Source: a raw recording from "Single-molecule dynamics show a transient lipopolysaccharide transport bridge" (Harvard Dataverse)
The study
The authors film bacteria (inferred to be live Escherichia coli) with one dye-labelled subunit, LptA, B, C, D or E, of the machine that carries LPS from the inner to the outer membrane. Recordings at 0.1 s per frame are for tracking; slower ones are for spot lifetimes.

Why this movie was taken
It belongs to the Figure 1 set, collected subunit by subunit. Cells are untreated and no stimulus is recorded. Yellow to white is LptE, the outer-membrane lipoprotein; the tag and exact dye are unknown. The file name includes "wt", "20-IPTG" and "JF", which the record does not explain. Blue is one inverted phase-contrast still from about 30 s earlier, repeated in every frame, so it cannot show change and may be offset. TIRF lights only the coverslip side of cells. Shown are the first 150 of 500 frames, 0.10 s apart (0 to 15.2 s), in a spot-rich 30.7 µm crop at 0.080 µm per pixel, smoothed, with a static background subtracted and fixed contrast; bright objects saturate. There is no bleach or drift correction. Spots can vanish by bleaching, blinking or leaving the lit zone; some may be dye on the glass.

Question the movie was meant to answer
Where are labelled LptE spots, and how, if at all, do they move over seconds?

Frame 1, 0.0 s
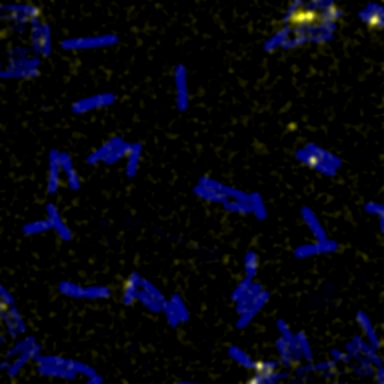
These rod-shaped bacteria, probably E. coli, build their outer leaflet from LPS made at the inner membrane. From other work, LptB2FG uses ATP to extract LPS and push it through LptC and a periplasmic LptA bridge to LptD, an outer-membrane β-barrel. LptE is a lipoprotein anchored in the outer membrane's inner leaflet that sits as a plug inside LptD, helping the barrel assemble and probably helping LPS insert into the surface. LptE in a translocon should therefore move as its barrel does, and outer-membrane barrels are typically slow and confined; unpartnered LptE might roam faster. Tracking labelled LptE over seconds probes that mobility, though a spot alone cannot show whether its translocon is bridged or carrying LPS.

At the start, detectable LptE is sparse. One of two side-by-side cells carries a single compact spot away from its poles, while most isolated rods show none above background. This probably reflects few labelled molecules in the lit zone rather than cells without LptE, which is essential. The brightest signal lies in crowded clumps, where several molecules, aggregates or trapped dye could contribute. A round spot on bare glass near the pair warns that not every spot is cellular LptE. Mobility cannot yet be judged.

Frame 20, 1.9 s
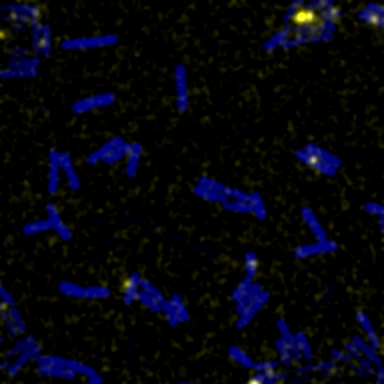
LptE in the side-by-side pair behaves as though it is held in place: its compact spot stays at the same site, away from the poles, for nearly 2 s, scattering by only about 0.03 µm. A freely roaming lipoprotein would probably have wandered along the cell or blurred. Confinement fits LptE plugged into a slow LptD barrel, perhaps among crowded outer-membrane proteins, but it does not show that the translocon is bridged to the inner membrane. Dye stuck to the glass beneath the cell would look equally still.

The off-cell spot fades, disappears and returns at the same position, which suggests a surface-bound dye that blinks. In the clump at the bottom edge of the field, one bright LptE spot is lost between about 0.6 and 0.8 s without a visible departure track, probably by bleaching or blinking, while a dimmer neighbour stays. The spot on the small upper-right cell falls to about half between 1.1 and 1.3 s but persists, perhaps because it held several labelled molecules and some went dark.

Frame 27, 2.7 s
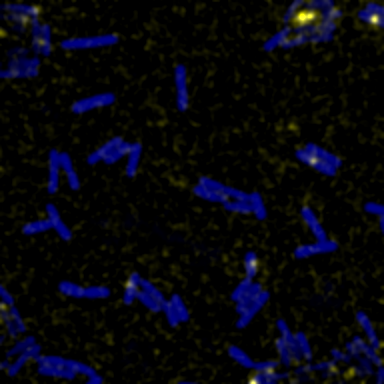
LptE in the side-by-side pair stays anchored: through 2.7 s its spot keeps the same off-pole site, brightening and dimming only within frame-to-frame flicker. For scale, a lipoprotein diffusing at an assumed 0.1 µm²/s would typically spread about 0.6 µm in this 0.8 s, which should be visible as wandering or blurring. The immobility therefore strengthens the case for tethering, probably to a slow LptD barrel, though a dye stuck beneath the cell is still not excluded.

The spots at the end of the lower-left chain and in the cell above the lower clump also hold their positions, so no tracked LptE shows directed or long-range motion.

Near the pair, the bare-glass spot, absent at 1.9 s, is faint by 2.2 s, clear by 2.4 s and weaker by 2.7 s. Recurring at what appears to be its earlier site supports a blinking, surface-bound dye, and shows that a spot's reappearance need not mean a new LptE molecule arriving.

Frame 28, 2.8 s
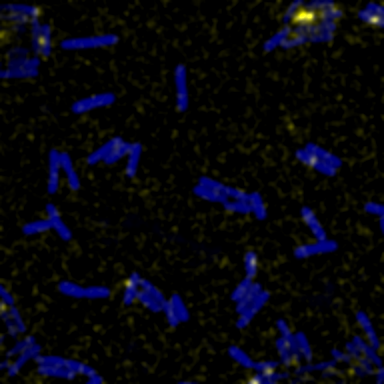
LptE shows no resolvable change of state over this single 0.1 s step. The spots in the side-by-side pair and in the cell above the lower clump stay in place, consistent with LptE held in slow LptD barrels. One step adds little to that case, however: at the assumed 0.1 µm²/s, even a free lipoprotein would typically move only about 0.2 µm, less than a spot's width. The evidence for confinement is the lack of accumulated displacement over nearly 3 s.

At the end of the lower-left chain, the LptE signal becomes more compact and its peak appears to shift slightly toward the cell edge. With so few photons, noise or unequal flicker of two nearby dyes could do this, so it is not yet a diffusive step. The brighter LptE spot in the upper-left cell is likewise within flicker and does not show recruitment.

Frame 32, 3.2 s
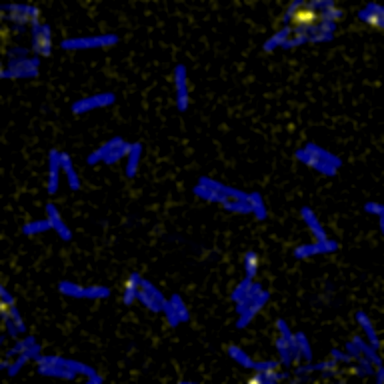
LptE in the side-by-side pair loses most of its detectable signal: its spot is clear at 2.8 s, drops by 2.9 s and stays near background through 3.2 s, with only a faint trace at the old site. No matching spot appears elsewhere along either cell, so photobleaching or a dark state of one or very few dyes is the likeliest cause. The LptE protein may still be sitting in its LptD barrel, and the loss should not be read as translocon disassembly. Departure from the lit zone is less likely after nearly 3 s of immobility, but a fast exit within one frame is not excluded. A return at the same site would favour blinking.

LptE in the cell above the lower clump and at the end of the lower-left chain keeps its place, with brightness changes within flicker. The chain's apparent shift does not build into a track, consistent with confined LptE. The bare-glass spot also stays put, so immobility alone still cannot separate confined LptE from stuck dye.

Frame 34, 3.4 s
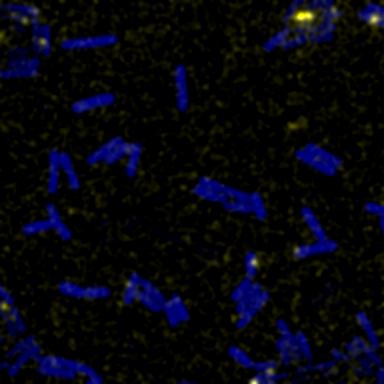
LptE in the side-by-side pair has not returned, and even the faint trace at its old site is no longer clear by 3.4 s. This leans toward bleaching, but 0.5 s of darkness cannot exclude a long blink.

Elsewhere, an LptE-like spot becomes clear at the free pole of the lower cell in the V-shaped pair, where there was only weak signal at 3.3 s. A dye leaving a dark state or a molecule entering the lit zone could do this. One frame cannot show that LptE was newly inserted or prefers poles.

In the upper-left clump, the corner spot brightens at 3.3 s, and at 3.4 s a second site about 1.2 µm away brightens while the corner is still visible. Both sites already carried weak signal, so these are separate dyes flickering, not one molecule jumping at a rate implausible for an outer-membrane lipoprotein.

LptE in the cell above the lower clump stays within about 0.15 µm of where it began. The chain-end LptE dims in place, not yet distinguishable from flicker.

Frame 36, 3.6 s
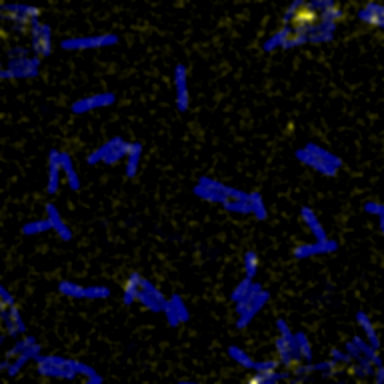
LptE, or another dye, brightens in place at the free pole of the V-shaped pair's lower cell at 3.5 s, then drops to a weak remnant at the same pole by 3.6 s, with no track along the cell. Its presence in consecutive frames makes it a real signal rather than noise. Such a sharp drop probably reflects blinking or bleaching of a dye. Because the membrane curves away from the glass at a pole, though, a mobile LptE could also lose much of its light with a small displacement. Dye touching the surface is a third option, so this is not evidence for polar insertion or translocon turnover.

LptE at the lower-left chain's end regains signal at the same site, so its dimming at 3.4 s was flicker. LptE in the cell above the lower clump stays confined, while the side-by-side pair remains dark at 0.7 s, further favouring bleaching. The bare-glass spot vanishes at 3.5 s and returns by 3.6 s, again behaving like stuck, blinking dye.

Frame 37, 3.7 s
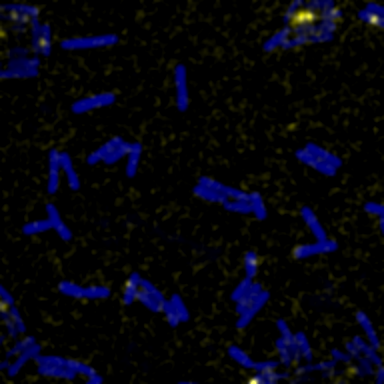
LptE, or another dye, is still detectable at the free pole of the V-shaped pair's lower cell: a weak spot remains at the same pole at 3.7 s, slightly clearer than at 3.6 s. Its dimming looks more like flicker than exit from the lit zone, and it shows no track along the cell. Dwelling of about 0.3 s is compatible with confinement but too short to establish it.

LptE in the cell above the lower clump and at the chain's end also stays put. LptE spots in the upper-left cell and the small upper-right cell sharpen in place, within the range of flicker, so this is not recruitment. The upper-right clump's bright signal is double-peaked, as it was from the start, so at least two emitting sites sit side by side there and nothing has split. The side-by-side pair has no convincing return after 0.8 s, still favouring bleaching, while the bare-glass dye only dims.

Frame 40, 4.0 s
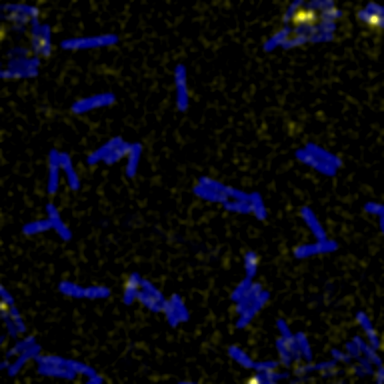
LptE, or another dye, keeps flickering at the free pole of the V-shaped pair's lower cell: its spot weakens by 3.8 s, is near background at 3.9 s and shows weak signal again at the same pole at 4.0 s, with no track along the cell. Blinking is the likeliest cause, though slight movement around the curved pole could also dim a molecule. Its visibility says nothing about how long a translocon lasts.

LptE in the small upper-right cell brightens in place by 3.8 s and stays bright through 4.0 s. Dyes leaving a dark state at a multi-dye site would explain this without recruitment. The upper-right clump's two peaks persist, supporting several emitters.

LptE above the lower clump now lies about 0.2 µm nearer the pole than at the start, while the chain-end spot has not moved. Such slow creep is far below free lipoprotein diffusion and would suit a barrel-bound LptE. The side-by-side pair shows only faint signal at 3.9 s, too weak to call a return.

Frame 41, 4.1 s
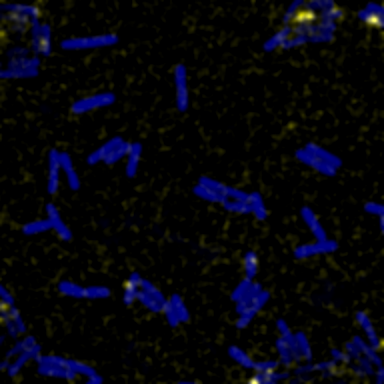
LptE shows no clear change of state in this 0.1 s step. In the cell above the lower clump it does not step further, but it remains about 0.2 µm poleward of where it started, so displacement has accumulated slowly over 4 s. The other followed spots have not shifted together with it, which argues against drift of the whole field. Slow travel of LptE in its LptD barrel could do this, and so could a slight movement of that cell.

At the chain's end, LptE becomes more compact and its peak lies about 0.1 µm toward the cell edge, much as at 2.8 s. This is close to the scatter expected of a dim, fixed spot.

A spot brightens beside the lower-right cells, at the edge of the field, where weaker signal had flickered earlier. A dye leaving a dark state would explain this better than new LptE insertion. The V-shaped pair's pole is dark, and the side-by-side pair shows no return after about 1.2 s, still favouring bleaching.

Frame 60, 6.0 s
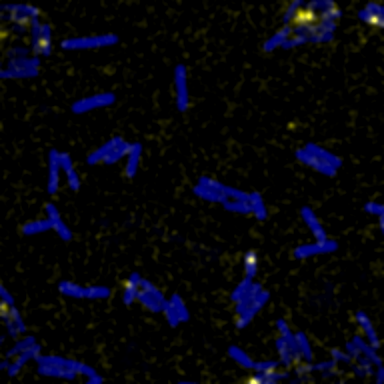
LptE in the cell above the lower clump is moving, slowly: by 6.0 s it has travelled about 0.19 µm since 4.1 s, from the cell's flank toward the midline and pole, and about 0.36 µm since the start. Its signal climbs from about 4.5 s and is strongest at 6.0 s. A molecule leaving the curved flank for the underside would enter brighter light, so movement may explain the rise without recruitment. The spot keeps the width of a point source, which argues against two fixed dyes trading brightness. The displacement corresponds to only about 0.005 µm²/s, slower than the 0.018 µm²/s reported for the barrel receptor CirA (PMC13043748). LptE riding in an LptD barrel fits, but tilting or sliding of this cell cannot be excluded.

At the V-shaped pair's lower pole, weak signal recurs around 4.4–5.4 s and then fades, favouring blinking there. The lower-right edge spot also blinks, returning briefly near 4.5 and 5.6 s. The side-by-side pair shows no compact return bright enough to match its first spot, still favouring bleaching.

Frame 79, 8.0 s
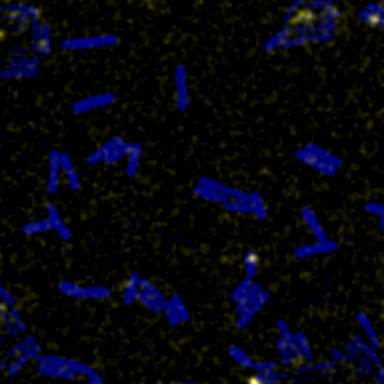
LptE in the cell above the lower clump travels a further 0.1 µm toward the pole by about 6.3 s and then settles there through 8.0 s. It now lies about 0.4 µm from where it started, so this is net displacement rather than jitter about one point, yet it stays within the 0.54 µm confinement diameter reported for the barrel receptor CirA (PMC13043748). LptE in a barrel exploring a small patch fits; a small movement of the cell would look the same. Its signal is weaker than at 6.0 s, so the earlier rise was not lasting accumulation.

Elsewhere many sites lose light in place within about 1.5 s: one upper-right clump peak halves near 6.5 s and the other near 7.9 s, the small upper-right cell's spot dims near 7.4 s, and a dim spot in the bottom-edge clump is lost near 7.9 s. Bleaching of dyes at multi-dye sites explains this better than LptE leaving.

LptE at the chain's end dims at 8.0 s but remains at its site. The bare-glass dye, last clear at about 7.4 s, is dark at 8.0 s, longer than its earlier gaps. The side-by-side pair keeps only a faint remnant at the old site.

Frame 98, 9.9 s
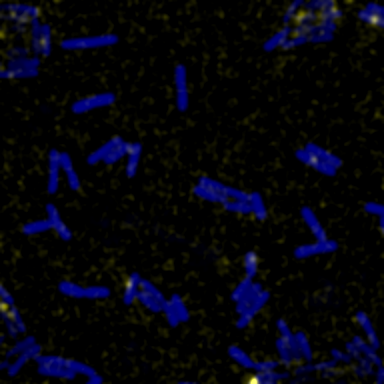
LptE, or another dye, is again detectable as a compact spot in the side-by-side pair at 9.9 s, within about 0.1 µm of its old off-pole site, after roughly 7 s without a clear spot. A faint, compact remnant has persisted at that site since the main loss, so a second dim dye flaring, or the first leaving a dark state, would explain the return, and my preference for bleaching of a single dye weakens. A different labelled molecule lighting up nearby is also possible, and one frame cannot show new insertion.

LptE at the chain's end is back to its usual brightness within 0.1 s of the dip at 8.0 s and holds its site through 9.9 s, so that dip was flicker and the molecule had not left. LptE above the lower clump stays parked near the pole, moving less than 0.05 µm in these 2 s, and dims moderately in place by 9.9 s. Its poleward movement has therefore stopped, as expected of a molecule reaching the edge of a small confinement zone or a cell that has settled. None of these changes shows translocons assembling or falling apart.

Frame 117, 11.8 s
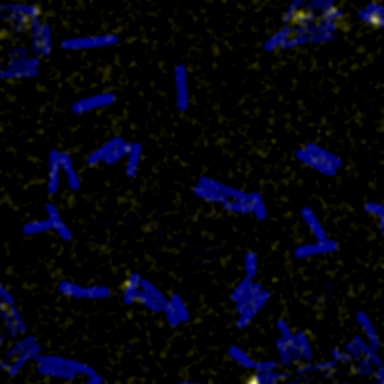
LptE in the cell above the lower clump goes dark after more than 10 s of visibility. Between about 10.1 and 10.7 s its spot shifts some 0.15 µm back from the pole, so its slow movement can reverse. Then the signal falls to background between 10.6 and 10.8 s and does not return through 11.8 s. So abrupt and complete a loss, with no track along the cell, is what bleaching of one dye, or a longer dark state, would give, with LptE perhaps still in its LptD barrel. A move around the curved pole is less likely, because the spot was heading the other way. The loss says nothing about translocon lifetime.

In the side-by-side pair, the compact spot lasts a single frame and only the faint remnant is left at its site; so brief a reappearance is weaker support for the same retained LptE than I suggested.

LptE at the chain's end persists through 11.8 s, with shifts under 0.1 µm, within the scatter of a fixed spot. This surviving spot continues to favour an immobile site.

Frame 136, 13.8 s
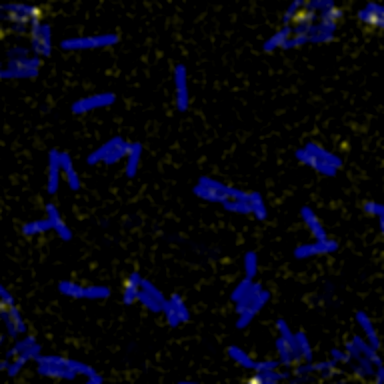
LptE at the lower-left chain's end stays confined through 13.8 s: it dims to about half between 12.0 and 12.7 s and recovers in place. A lipoprotein roaming at the assumed 0.1 µm²/s would typically have spread about 0.9 µm in these 2 s, so an anchor, probably a slow LptD barrel, still fits better.

Beyond the other end of the side-by-side pair, weak off-cell signal appears from about 12.4 s and flares at 13.8 s. It lies about 4.5 µm from the earlier bare-glass dye, so it is a different emitter, probably another dye reaching or lighting up on the surface. The first bare-glass dye has stayed dark since about 7.5 s and has probably bleached. The same now looks likely for the roughly 3 s of darkness above the lower clump, though a long dark state is not excluded. The pair keeps only its faint remnant, slightly brighter around 12.7–13.2 s.

In the upper-left clump, the corner spot strengthens in place after about 12 s. The bright signal at the bottom-edge clump dips around 12.9–13.3 s and recovers. Both suit dyes switching at multi-dye sites rather than LptE turnover.

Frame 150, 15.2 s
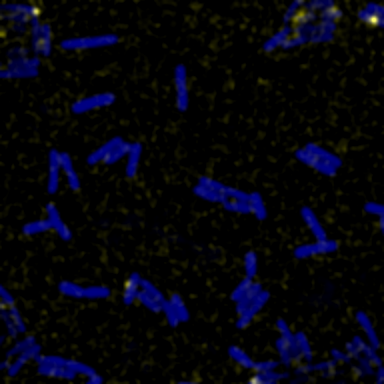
LptE at the lower-left chain's end is still held in place at the close of the record: its spot flickers but stays at the same cell edge through 15.2 s, scattering by only about 0.04 µm in each direction over the whole 15 s. At the assumed 0.1 µm²/s, a free lipoprotein could have explored most of this roughly 2 µm cell. Yet it is also stiller than the barrel receptor CirA, which wanders in zones about 0.54 µm across (PMC13043748). A slow LptD barrel alone may therefore not explain it; an extra anchor, an aggregate, or dye stuck at the cell edge could, and a bridge to the inner membrane cannot be inferred.

The newer off-cell emitter beyond the pair drops at once after its flare and then flickers weakly at the same place, another stuck, blinking dye. LptE above the lower clump has not returned after more than 4 s, which favours bleaching without excluding a long dark state. The small upper-right cell keeps its spot in place and the upper-left corner spot stays bright, while signal at the bottom-edge clump weakens after about 14.2 s, consistent with dyes blinking or bleaching rather than LptE leaving.

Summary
LptE is a lipoprotein plug inside the LptD β-barrel. From other work, this outer-membrane complex receives LPS that LptB2FG extracts using ATP and sends across the LptC–LptA bridge. Here, most of the few detectable LptE spots stay in place and mainly switch on and off. The side-by-side pair's spot holds its off-pole site until 2.8 s, is largely lost by about 2.9 s, leaves a faint remnant and flares for one frame at 9.9 s. LptE at the lower-left chain's end persists, with flicker, to 15.2 s, as does the spot in the small upper-right cell. LptE above the lower clump is the exception: it creeps about 0.4 µm toward the pole over the first 6.3 s, pauses, shifts slightly back, and is lost abruptly between 10.6 and 10.8 s. The upper-right clump's peaks fall near 6.5 and 7.9 s, probably because dyes bleach. No loss shows a departure track, so none is evidence of translocons coming apart.

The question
The movie answers partly. Detectable LptE spots lie at off-pole, near-pole and cell-edge sites, and in clumps, while most isolated rods show none. None travels the length of a cell. The chain's end scatters by only about 0.04 µm in each direction over 15 s, and the pair's spot by about 0.03 µm while visible. The moving spot covers ground at only about 0.005 µm²/s. All are far slower than the 0.1 µm²/s assumed for a free lipoprotein, and spots in a companion LptB recording move much more. For comparison, the barrel receptor CirA diffuses at 0.018 µm²/s within zones about 0.54 µm across (PMC13043748). The moving LptE fits within such a zone; the still ones are stiller, so an extra anchor, aggregates or stuck dye remain possible. The sample is small, dye on glass also stays still, and fast molecules could blur away. A bridge to the inner membrane, LPS transport and translocon lifetime cannot be judged.

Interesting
1. Spots recur where LptE, or another dye, was seen before. The upper-left clump's corner signal is weak at 0.0 s, fainter around 4–6 s and strongest at 15.2 s, always at one site. This could be an anchored molecule blinking, or several molecules in a stable outer-membrane patch. Confidence is moderate for recurrence, low for a patch. Two-colour imaging with LptD, plus measured blinking of fixed dye, would test it.

2. The strongest signal favours clumps, and some clumped cells look patchy in the phase still. Damaged envelopes may trap dye or aggregated LptE. Confidence is low, because overlap, focus and image processing could contribute. A membrane-permeability stain and an untagged strain given the same dye would help.

3. LptE above the lower clump moves from the cell's flank toward the midline and pole, brightening as it goes, while other spots stay within about 0.05 µm. It could be a barrel-bound molecule crossing a small confinement zone. Confidence is high for the movement and low for the cause, because the cell itself may have tilted or slid. Filming the cell outline alongside LptE and a second envelope marker would separate these.

